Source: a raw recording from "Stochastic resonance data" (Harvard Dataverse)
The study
The authors record isolated rabbit sinoatrial node (heart pacemaker) cells in perforated-patch current clamp, inject sine-wave or noise currents of different amplitudes, and image calcium, to examine what such input does to the cells' activity.

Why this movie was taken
It is one of forty calcium recordings with noise, each with its own 10 s baseline; some may be repeat trials on one cell. No stimulus for 0-10 s (frames 1-250); white-noise current, listed amplitude 25 pA, through the patch pipette for 10-20 s (frames 251-500). No drug is listed. Top: calcium indicator fluorescence (dye not recorded), grey, fixed contrast. Bottom: same field as smoothed dF/F, black 0 to white 0.78, relative to each pixel's slowly varying 25th percentile, so sustained levels may be hidden; movement or focus shifts also show. 500 frames, 40 ms each, the whole 20 s; each averages 16 camera frames (400 per second, inferred), binned 2x2, so faster events are blurred. Voltage is not shown, pixel size is unknown, and other cells or debris may be in view. Straight steps or fine grids in the background are probably camera artefacts.

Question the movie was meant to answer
Does the cell's calcium activity differ between the baseline and the noise period, and if so, how?

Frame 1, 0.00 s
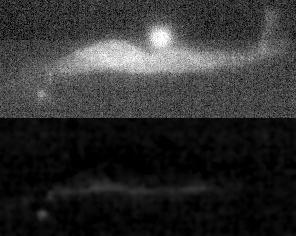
A single sinoatrial node cell, the pacemaker type that sets heart rate, lies loaded with calcium indicator, its thicker body, probably the nuclear region, tapering toward thin ends. The very bright sphere against its flank could be a bleb, a rounded cell or debris; the frame cannot settle which. In firing pacemaker cells, as known from other work, HCN channels, calcium channels and local ryanodine-receptor releases near the membrane depolarise the cell through sodium-calcium exchange until L-type channels open. The calcium entering triggers release from the sarcoplasmic reticulum throughout the cell, and SERCA and the exchanger then clear it. Near threshold, small currents can decide whether local releases grow into a beat, so the injected noise will test whether random input alters this cell's calcium activity after its 10 s baseline.

At this moment the cell receives no stimulus and is not in a strong whole-cell transient: dF/F is low, with a faint rise in a narrow strip along the length of the body. That strip could be calcium left from an earlier transient or a modest release under the membrane, but it hugs one edge, and the small spot beyond the cell's tapered end also brightens, so slight movement or focus shift is equally plausible. One frame cannot show whether the cell is beating or dormant.

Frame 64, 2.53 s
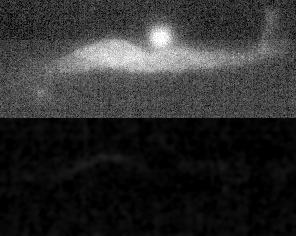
The pacemaker cell is quiet in calcium terms while its body shifts slowly sideways. The faint dF/F strip along one flank fades by about 1.4 s, and a matching strip grows along the opposite flank over the thick part of the body, peaks near 2.0 s and has fallen to about half by 2.5 s. The thick body's outline moves toward the sphere's side over the same 2 s while the sphere itself stays still. A strip that swaps edges while the interior stays dark is what a moving cell border produces, and the small spot beyond the tapered end changes with it. This makes movement the better reading of the strip in the first note, rather than residual calcium or release under the membrane.

The shift takes a second or more, too slow for a beat's twitch, so drift of the loosely attached cell, or a pull from the pipette, is more likely. No frame in this interval holds a whole-cell transient. The cell is probably dormant or between infrequent beats, although very small local releases could be hidden in the background flicker.

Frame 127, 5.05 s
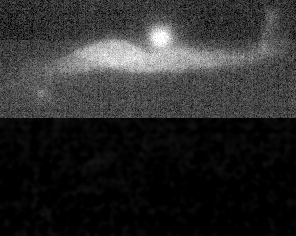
The pacemaker cell stays quiet through this half of the baseline: in no frame does its interior brighten along the whole length as it would in a triggered, cell-wide calcium release. The only signals are faint strips at its borders. The strip on the sphere-facing flank at 2.53 s keeps fading, and the opposite flank carries one by about 3.0 s. That one weakens near 3.4 s, returns at about 3.8 s with the tapered end and the spot beyond it, then lingers and is almost gone by 5.05 s.

This supports movement over calcium release. The thick body swings back from the sphere's side over about a second and then hovers near its middle position, so slow, passive flexing fits. The sphere's sharp border shows no matching strip and does not move, so the thick body and tapered end are probably flexing locally, perhaps from bath flow or the pipette, rather than the whole field shifting.

The cell is probably dormant. Without voltage, any subthreshold oscillations stay invisible, and very small local releases could be lost in the flicker.

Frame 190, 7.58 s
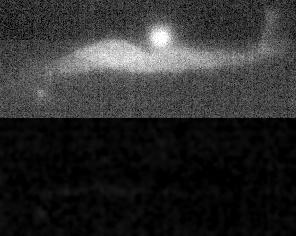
The pacemaker cell remains without a cell-wide calcium transient, so this stretch of baseline again looks dormant. Its thick half sways once: a faint dF/F strip builds along the flank facing the sphere from about 5.1 s, is strongest near 5.9 s and fades by about 7.0 s, while the opposite flank takes over from 6.7 s, is strongest near 7.2 s and is weaker but still present at 7.58 s. The interior between them stays dark, whereas calcium released under the membrane should spread inward within tens of milliseconds.

The spot beyond the tapered end brightens with the second strip, so it probably moves with that end, while the sphere and the other half of the cell stay quiet. That supports local flexing, perhaps because the other half is better anchored. The swing takes over a second, like the earlier ones. A beat's twitch is unlikely, with no calcium rise to drive it.

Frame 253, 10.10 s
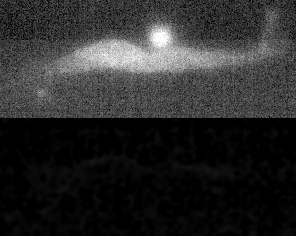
The pacemaker cell completes its 10 s baseline without a single cell-wide calcium transient in any frame, so it looks dormant. No small release rises above the flicker in both halves of the interior either. Its thick half sways again: the faint dF/F strip on the flank away from the sphere lingers to about 8.7 s, then the sphere-facing flank takes over by about 9.1 s and is sharpest near 9.45 s. The interior stays dark throughout, and the spot beyond the tapered end fades as the strip swaps sides, again favouring movement.

At 10.10 s the noise has run for only about 0.1 s. The strip is weakening, and a faint one appears on the same side of the thinner half, so the flexing may now reach that half. This is too weak to call calcium release or a response. Membrane capacitance smooths fast current, so noise may need a chance run of depolarising input, or several, to reach threshold.

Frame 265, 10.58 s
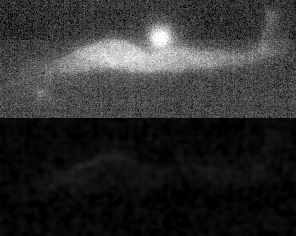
The pacemaker cell may be starting its first cell-wide calcium rise of the moments seen, about 0.6 s into the noise. Until 10.50 s it looks as it did in the baseline: the sphere-facing strip fades, returns briefly toward the tapered end at 10.34 s, and is gone by 10.42 s, which still fits flexing. At 10.58 s, within 80 ms, a weak dF/F rise fills the interior of the thick half and reaches along the thinner half, with no dark core between the borders.

That near-simultaneous spread suits an action potential opening L-type channels along the membrane and triggering store release, rather than a wave crawling from one site. If so, this frame probably averages the onset, and the noise may have helped push the membrane to threshold. The rise is still small and strongest at the sphere-facing border, so movement may add to it, and a focus shift or modest subthreshold release is possible. A true transient should brighten strongly within the next few frames.

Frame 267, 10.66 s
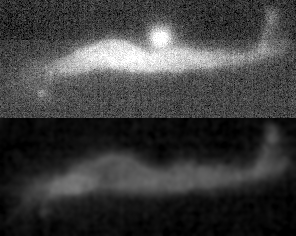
The pacemaker cell fires a cell-wide calcium transient, its first in the recording. By 10.62 s dF/F has risen from one end to the other, and at 10.66 s it reaches about 0.2 along most of the body and nearly 0.3 toward the tapered end, with the raw fluorescence clearly brighter too. This settles the doubt in my last note: movement or a small subthreshold release cannot explain it. With no front travelling along the cell, an action potential probably opened L-type channels and triggered store release almost everywhere within a frame or two.

The core of the thick body lags its rim at 10.62 s and catches up by 10.66 s, as expected if calcium reaches the probable nucleus by diffusion. The tapered end beside it rises most, perhaps because it holds more store membrane. The bent far end joins in, so it probably belongs to this cell, whereas the sphere shows no clear rise, which favours debris or saturated dye.

One beat about 0.6 s into the noise fits noise-assisted firing but could be coincidence.

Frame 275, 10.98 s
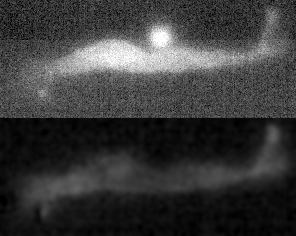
The cell holds its calcium raised for about 0.3 s while its tapered end twitches. Along the body dF/F sags only slowly from its peak near 10.70 s, and at 10.98 s it still stands at about two thirds of that peak on average. SERCA and the sodium-calcium exchanger should already be removing calcium, so this slow sag suggests that entry or release continues, perhaps because the action potential is prolonged; voltage is not shown to confirm it.

The tapered end behaves differently: it brightens until about 10.78 s, when the rest is fading, and its outer border sharpens. The spot beyond it develops a dark-bright pair and shifts slightly toward the body. Both ease by 10.98 s, so contraction probably pulled this end inward and bunched more dye into it, which explains its excess better than the extra store membrane I suggested.

The thick body's core, which lagged on the rise, now outlasts its surroundings, supporting a nucleus that fills and empties by slow diffusion. The bent far end also stays raised, through slower clearance or movement. No second beat appears.

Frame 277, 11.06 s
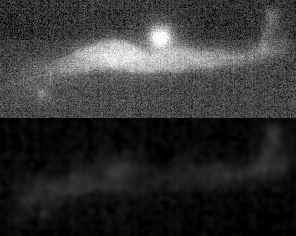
The cell abruptly speeds up its clearance and begins to relax. After sagging slowly for about 0.3 s, dF/F halves along the whole length within the next 80 ms, several times the earlier rate, leaving a faint rise about half a second after onset. Pumps and exchangers working alone should slow as calcium falls, so this acceleration suggests that calcium entry and release have just stopped, probably because the membrane repolarised, leaving SERCA and the sodium-calcium exchanger unopposed all along the cell. In pacemaker cells generally, the exchanger's inward current during and after this phase helps depolarise the membrane toward the next beat, but without voltage neither step can be checked here.

The tapered end loses the excess it held at 10.98 s and the dark-bright pair at the spot beyond it disappears, so the contracted end has probably returned close to its resting position. An oval patch in the thick body is now that half's clearest signal, further supporting a nucleus that empties slowly by diffusion. The bent far end fades alongside the rest, with only a slight lag. No second beat has begun.

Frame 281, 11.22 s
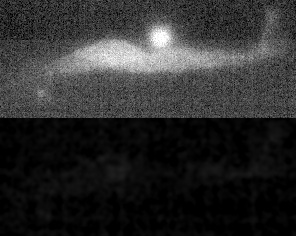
The cell nearly finishes clearing its beat's calcium and approaches its resting level, about 0.65 s after onset. Most of the remaining dF/F goes within the first 80 ms, from the tapered end and the middle of the cell first, and the bent far end follows by about 11.18 s. That order fits SERCA and sodium-calcium exchangers emptying the cytoplasm quickly.

The oval patch in the thick body is the last clear signal: it still stands out at 11.18 s and is faint at 11.22 s. This again supports a nucleus. In rat ventricular myocytes, nuclear calcium follows the cytoplasm late and largely by diffusion through nuclear pores (PMC6373492), and the same route would delay its fall here. A weaker remnant also lingers in the thinner half toward the bent end, perhaps cytoplasm that clears more slowly.

No new rise follows. The cell is quiet again although the noise continues, so one beat did not immediately start rapid firing. Whether the pacemaker is slowly depolarising again cannot be seen without voltage.

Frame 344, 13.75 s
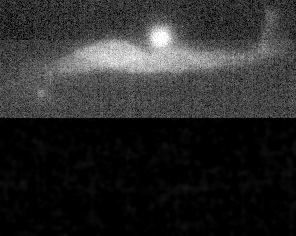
The pacemaker cell fires no further beat for about 2.5 s after the first, but it is not silent: small, brief calcium events now appear that were absent in the baseline. The clearest starts at 12.27 s as a focal spot in mid-body, covers most of the cell by 12.31 s, and is gone by about 12.43 s. Weaker ones follow at about 13.03 and 13.31 s, with a single-frame spot in mid-body at 12.91 s. The fluorescence rises only about 1-5%, roughly a tenth of the beat, and it fills the interior of both halves rather than one border while the sphere and background stay steady, so calcium fits better than flexing.

The focal start suggests ryanodine-receptor release that recruited neighbouring stores. The near-simultaneous spread could equally reflect noise-driven depolarisations opening a few calcium channels along the membrane. Local releases in beating rabbit pacemaker cells last about 44 ms on average (PMC3695077); these are of similar brevity or somewhat longer, but wider.

The probable nucleus has emptied by 11.62 s, and a weak flexing strip on the flank away from the sphere fades after about 12.1 s. The small events do not reach a beat, so the noise has not produced regular firing.

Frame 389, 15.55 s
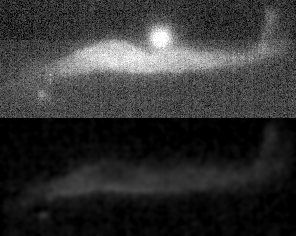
The pacemaker cell keeps producing small calcium events and then fires a second cell-wide transient about 5 s after the first. At 14.03 s a rise of about 2-4% fills both halves and fades within about 0.1 s, a fainter one follows at 14.72 s, and another spans the body at 15.04-15.08 s. Like those before 13.75 s, they fit local releases or weak channel openings that stop short of threshold. None leads directly to the beat: about 0.4 s of quiet follows the last, apart from a strip on the flank away from the sphere that fits flexing.

The beat itself is first faintly visible at 15.51 s, and by 15.55 s dF/F has risen from the tapered end to the bent far end. The core of the thick body, the probable nucleus, is dimmer than its surroundings, as on the first beat's rise and unlike its decay, so this is an early moment. An action potential again probably triggered release throughout the cell, while flexing may add to the brighter flank.

Two beats and several small events during noise, against none in the baseline, make coincidence less likely, but firing remains sparse, suggesting that the noise reaches threshold only occasionally.

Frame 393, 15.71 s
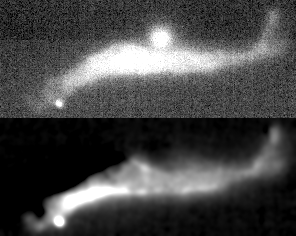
The pacemaker cell completes the upstroke of its second beat and contracts, confirming that 15.55 s was early in the transient. dF/F climbs along the whole length by 15.63 s, then nearly levels off in the thin stretch toward the bent end, which moves least, at about 0.33 against 0.19 in the first beat. That synchronous rise again fits an action potential triggering release throughout the cell, and this time more calcium seems to be delivered.

Contraction follows and is far stronger than before: the tapered end bends away from the sphere's side, the thick body's bulge shifts toward mid-cell, and the spot beyond the end is pulled inward several times further than in the first beat and sharpens, probably into focus. The intense band along the leading flank and the dark trailing border are therefore largely displacement, not local release, and the probable nucleus cannot be read reliably here. A larger calcium transient should recruit more cross-bridges, so it probably explains much of the stronger shortening. Stores refilled by the first beat after a long quiet period, or looser attachment, could contribute. Clearance has not clearly begun.

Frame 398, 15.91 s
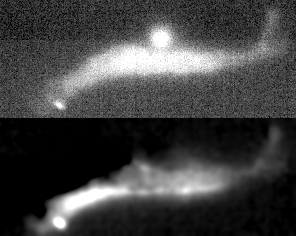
The cell passes its peak contraction and starts clearing the second beat's calcium. The tapered end and the spot beyond it keep moving inward and away from the sphere's side until about 15.79-15.83 s, then swing partly back by 15.91 s, where the spot is elongated, probably smeared by its return within one averaged frame. Peak displacement comes after calcium has nearly levelled off, as expected because myofilaments shorten and relax more slowly than calcium rises.

Calcium falls unevenly: the thin stretch and bent far end dim most by 15.91 s and the thick body's bulge fades, while a patch in the thinner half persists. SERCA and sodium-calcium exchangers probably empty the thin regions sooner. The patch may mark thicker cytoplasm, slow diffusion from a second nucleus, or dye bunched by shortening. It makes the weak remnant there after the first beat more believable. The intense flank band narrows as the end returns, confirming that displacement contributes strongly to it.

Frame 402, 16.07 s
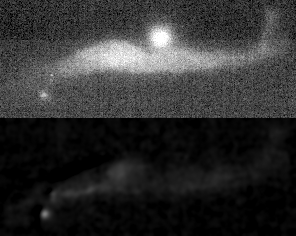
The cell relaxes and clears most of the second beat's calcium. dF/F drops steeply along the whole length until about 16.03 s, then more gently, leaving only a faint rise by 16.07 s. SERCA and the sodium-calcium exchanger probably lower cytosolic calcium enough for the myofilaments to let go, so the tapered end swings outward and the thick body's bulge slides back toward it. The flank band collapses as the end returns, but a thin strip and a dark-bright pair at the spot beyond it show that recoil is nearly, not fully, complete.

As in the first beat, an oval patch in the thick body becomes that half's clearest interior signal from 16.03 s. It moves back with the bulge, so it belongs to the cell, and its slow decay again fits a nucleus emptying by diffusion. The patch in the thinner half has almost gone by 16.07 s, which weakens my suggestion of a second nucleus and favours thicker cytoplasm or bunched dye. No third beat has started.

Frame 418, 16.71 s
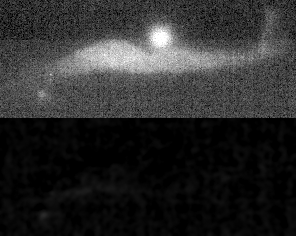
The cell finishes its second beat: the tapered end completes its recoil and the remaining calcium clears. By 16.19 s the intense flank band and the dark-bright pair at the spot beyond the end are gone, with the spot shifted slightly outward, so the myofilaments have probably relaxed fully. The thinner half keeps a weak dF/F until about 16.19 s, a little longer than I implied, then fades as SERCA and the sodium-calcium exchanger restore resting calcium.

The oval patch in the thick body is again the last clear interior signal, faint at 16.27 s and barely distinguishable by 16.39 s. Its repeated late decay, now with the end nearly still, favours slow diffusion out of a nucleus over a contraction effect.

A faint strip then lies along the flank away from the sphere through 16.71 s, resembling the earlier flexing. No third beat follows despite continuing noise, so this beat, like the first, did not set off rapid firing.

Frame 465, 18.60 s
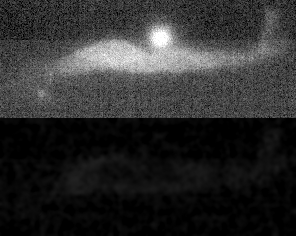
The cell appears to be starting a third beat, about 3 s after the second began. It stays quiet from 17.03 to 18.56 s, apart from a faint strip on the sphere-facing flank around 17.2-17.7 s that fits flexing. The small interior events seen between the first two beats do not recur here, although the noise continues, so such events are not needed shortly before a beat. At 18.60 s a weak dF/F rise, only about 0.03, spans the cell from the tapered end to the bent far end.

Both borders of the thick body brighten together around a darker core, the probable nucleus, whereas flexing brightens one border at a time. In both earlier decays the core outlasted its surroundings, so this pattern suggests an upstroke, with calcium entering and being released in the cytoplasm before diffusing into the nucleus. The tapered end and the spot beyond it show no inward pull, as expected before contraction.

An action potential is the likely trigger, but a subthreshold release or focus shift remains possible until the signal grows. If confirmed, the unequal intervals of about 5 and 3 s would suit chance threshold crossings, though two intervals cannot establish that.

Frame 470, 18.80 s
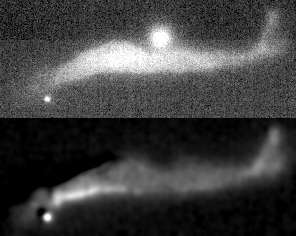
The cell fires its third beat, confirming that the weak rise at 18.60 s was an upstroke. By 18.64 s dF/F has jumped along the whole length with no travelling front, as expected if an action potential triggers release throughout. The core of the thick body, the probable nucleus, again lags its surroundings.

Contraction follows within one or two frames: the tapered end starts moving inward and away from the sphere's side by 18.68 s, and by about 18.76 s it and the sharpened spot beyond it nearly stop. Calcium in the steadier thinner half levels off around 18.68-18.72 s at about 0.25 and dims slightly by 18.80 s, so clearance is probably just starting to win. The flank band is again largely displacement.

This contraction is intermediate: the spot moves more than twice as far as in the first beat but under a third as far as in the second. Peak calcium in the thin stretch ranks the same way, about 0.19, 0.34 and 0.25, so shortening probably follows the amount of calcium delivered. The weakest release came after more than 10 s of quiet and the strongest after 5 s, so simple refilling with rest does not fit; stores that leaked during long quiescence fit the first beat better.

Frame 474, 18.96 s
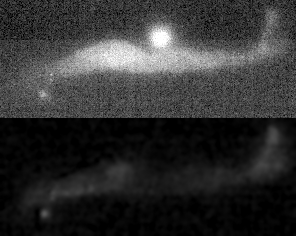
The cell clears its third beat's calcium and relaxes. dF/F falls steadily along the whole length from 18.84 s, and by 18.96 s only a faint rise remains, as expected when SERCA and the sodium-calcium exchanger outpace release. The tapered end swings outward as the myofilaments let go: its flank band and the dark trailing border fade together, again marking them largely as displacement, and the spot beyond it moves outward and blurs, probably leaving focus.

An oval patch in the thick body stands out from its surroundings by 18.92 s, repeating the late decay that fits a nucleus emptying by diffusion. The bent far end also outlasts the thinner half, unlike at the second beat, so my idea that thin regions clear sooner does not hold there; movement may contribute.

Only about 0.36 s after the first visible rise, this transient is nearer to rest than the second was at a similar or later stage. A smaller store release or faster uptake after the shorter interval could explain that.

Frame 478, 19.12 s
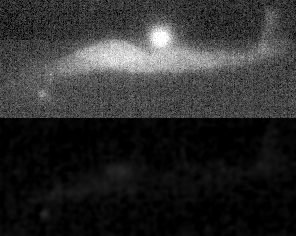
The cell completes the third beat's recovery, about 0.5 s after its first visible rise. dF/F along the body and bent far end falls to a few hundredths by 19.04 s, then creeps toward baseline, as expected when SERCA and the sodium-calcium exchanger slow as calcium nears rest. The far end's excess is almost gone by 19.04 s, so its lag is only about 0.1 s. A similar brief lag followed the first beat, which suggests slightly slower local clearance, although motion could contribute.

The oval patch in the thick body is again the last clear interior signal, faint but distinct at 19.12 s. Seen after all three beats, and with the tapered end now almost still, it strongly favours calcium diffusing slowly out of a nucleus.

This is the shortest of the three transients: at half height in the thin stretch it lasts about 0.30 s, against 0.43 and 0.37 s for the first and second. Its final fall is about as steep as the first beat's, so the difference lies mainly in how long calcium stays raised. A briefer action potential after the shorter interval would explain that, as would a smaller total release, but voltage is not shown. No fourth beat has begun.

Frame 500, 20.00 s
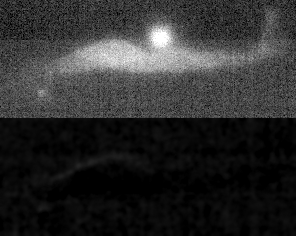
The cell empties the last of its third beat's calcium and ends the recording quiet, its thick half swaying again. The oval patch is fainter by 19.28 s and almost gone by 19.40 s, about 0.8 s after onset, completing the slow decay expected of a nucleus.

A thin strip lies along the sphere-facing flank briefly near 19.6 s, then returns by 19.8 s and persists at 20.00 s while the interior darkens. A beat would have filled the cell within about 80 ms, as the earlier ones did, so the thick half is probably flexing as it did in the baseline.

Overall, the cell shows no whole-cell transient and no small interior event in the 10 s baseline, but during noise it fires three beats, about 5 and 3 s apart, with at least six small, brief calcium events between the first two. This fits a dormant pacemaker whose membrane noise occasionally carries to threshold and sometimes stops short of it, rather than restored rhythm. The small events begin only after the first beat, so calcium loaded by that beat could also have prompted them. With one recording, no voltage and no period after the noise, chance spontaneous beats remain possible.

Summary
This sinoatrial node cell behaves as a dormant pacemaker that beats occasionally during injected noise. In such cells generally, HCN channels, calcium channels and sodium-calcium exchange driven by local store releases depolarise the membrane until L-type channels open and trigger cell-wide calcium release.

From 0 to 10 s, no frame shows a cell-wide transient. Faint dF/F strips alternate between the flanks, which fits slow flexing. During noise the cell fires three transients, first visible at about 10.58, 15.51 and 18.60 s. Each rises along the whole cell with no resolved travelling front, so an action potential is the likely trigger, although voltage is not shown. In the first beat calcium sags slowly for about 0.3 s, then falls abruptly. Between the first two beats at least six small events (about 1-5% in raw fluorescence, roughly 0.1 s or less) appear at 12.3-15.1 s; the clearest starts as a spot in mid-body and covers most of the cell within a frame. The tapered end pulls inward in each beat, most in the second. Most calcium clears within about 0.5 s, and an oval patch, probably the nucleus, empties last.

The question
Yes, calcium activity differs. The baseline holds no cell-wide transient and no small interior event above the flicker. The noise period holds three transients (10.58-11.22, 15.51-16.39 and 18.60-19.40 s) plus the small events at 12.31, 13.03, 13.31, 14.03, 14.72 and 15.06 s, none of which recur between the second and third beats.

The movie answers the descriptive question clearly but the cause only partly. Noise-assisted threshold crossing is plausible, and intervals of about 5 and 3 s suit sparse, irregular firing rather than restored rhythm. In another recording with the same listed current (576), a quiet cell also fires first about 0.55 s into the noise, but then beats regularly. In a third (596), sparse, irregular transients occur before noise as well as during it, so three beats without voltage or a period after noise cannot exclude coincidence. The dF/F baseline may also hide sustained calcium changes.

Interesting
First, small calcium events fill both halves of the cell after the first beat. They may be local ryanodine-receptor releases that recruit neighbours, or channel openings by subthreshold noise. Dormant guinea pig pacemaker cells have small, disorganised local releases (PMC8063038). I am confident the events are real but not of their source; aligning them with voltage and the noise trace, or blocking ryanodine receptors, would separate these.

Second, contraction follows calcium: the thin stretch peaks at about 0.19, 0.34 and 0.25 in the three beats, and the pull on the tapered end ranks the same way. The weakest release follows the longest rest, so stores may run down during quiescence. Confidence is moderate for the ranking and low for the cause; caffeine-evoked release after varied rests would test it.

Third, an oval patch in the thick body lags on upstrokes and outlasts its surroundings after all three beats. It is probably a nucleus filling and emptying by diffusion, as in ventricular myocytes (PMC6373492). I am fairly confident; a nuclear stain with line-scan imaging and a calibrated dye would test it.

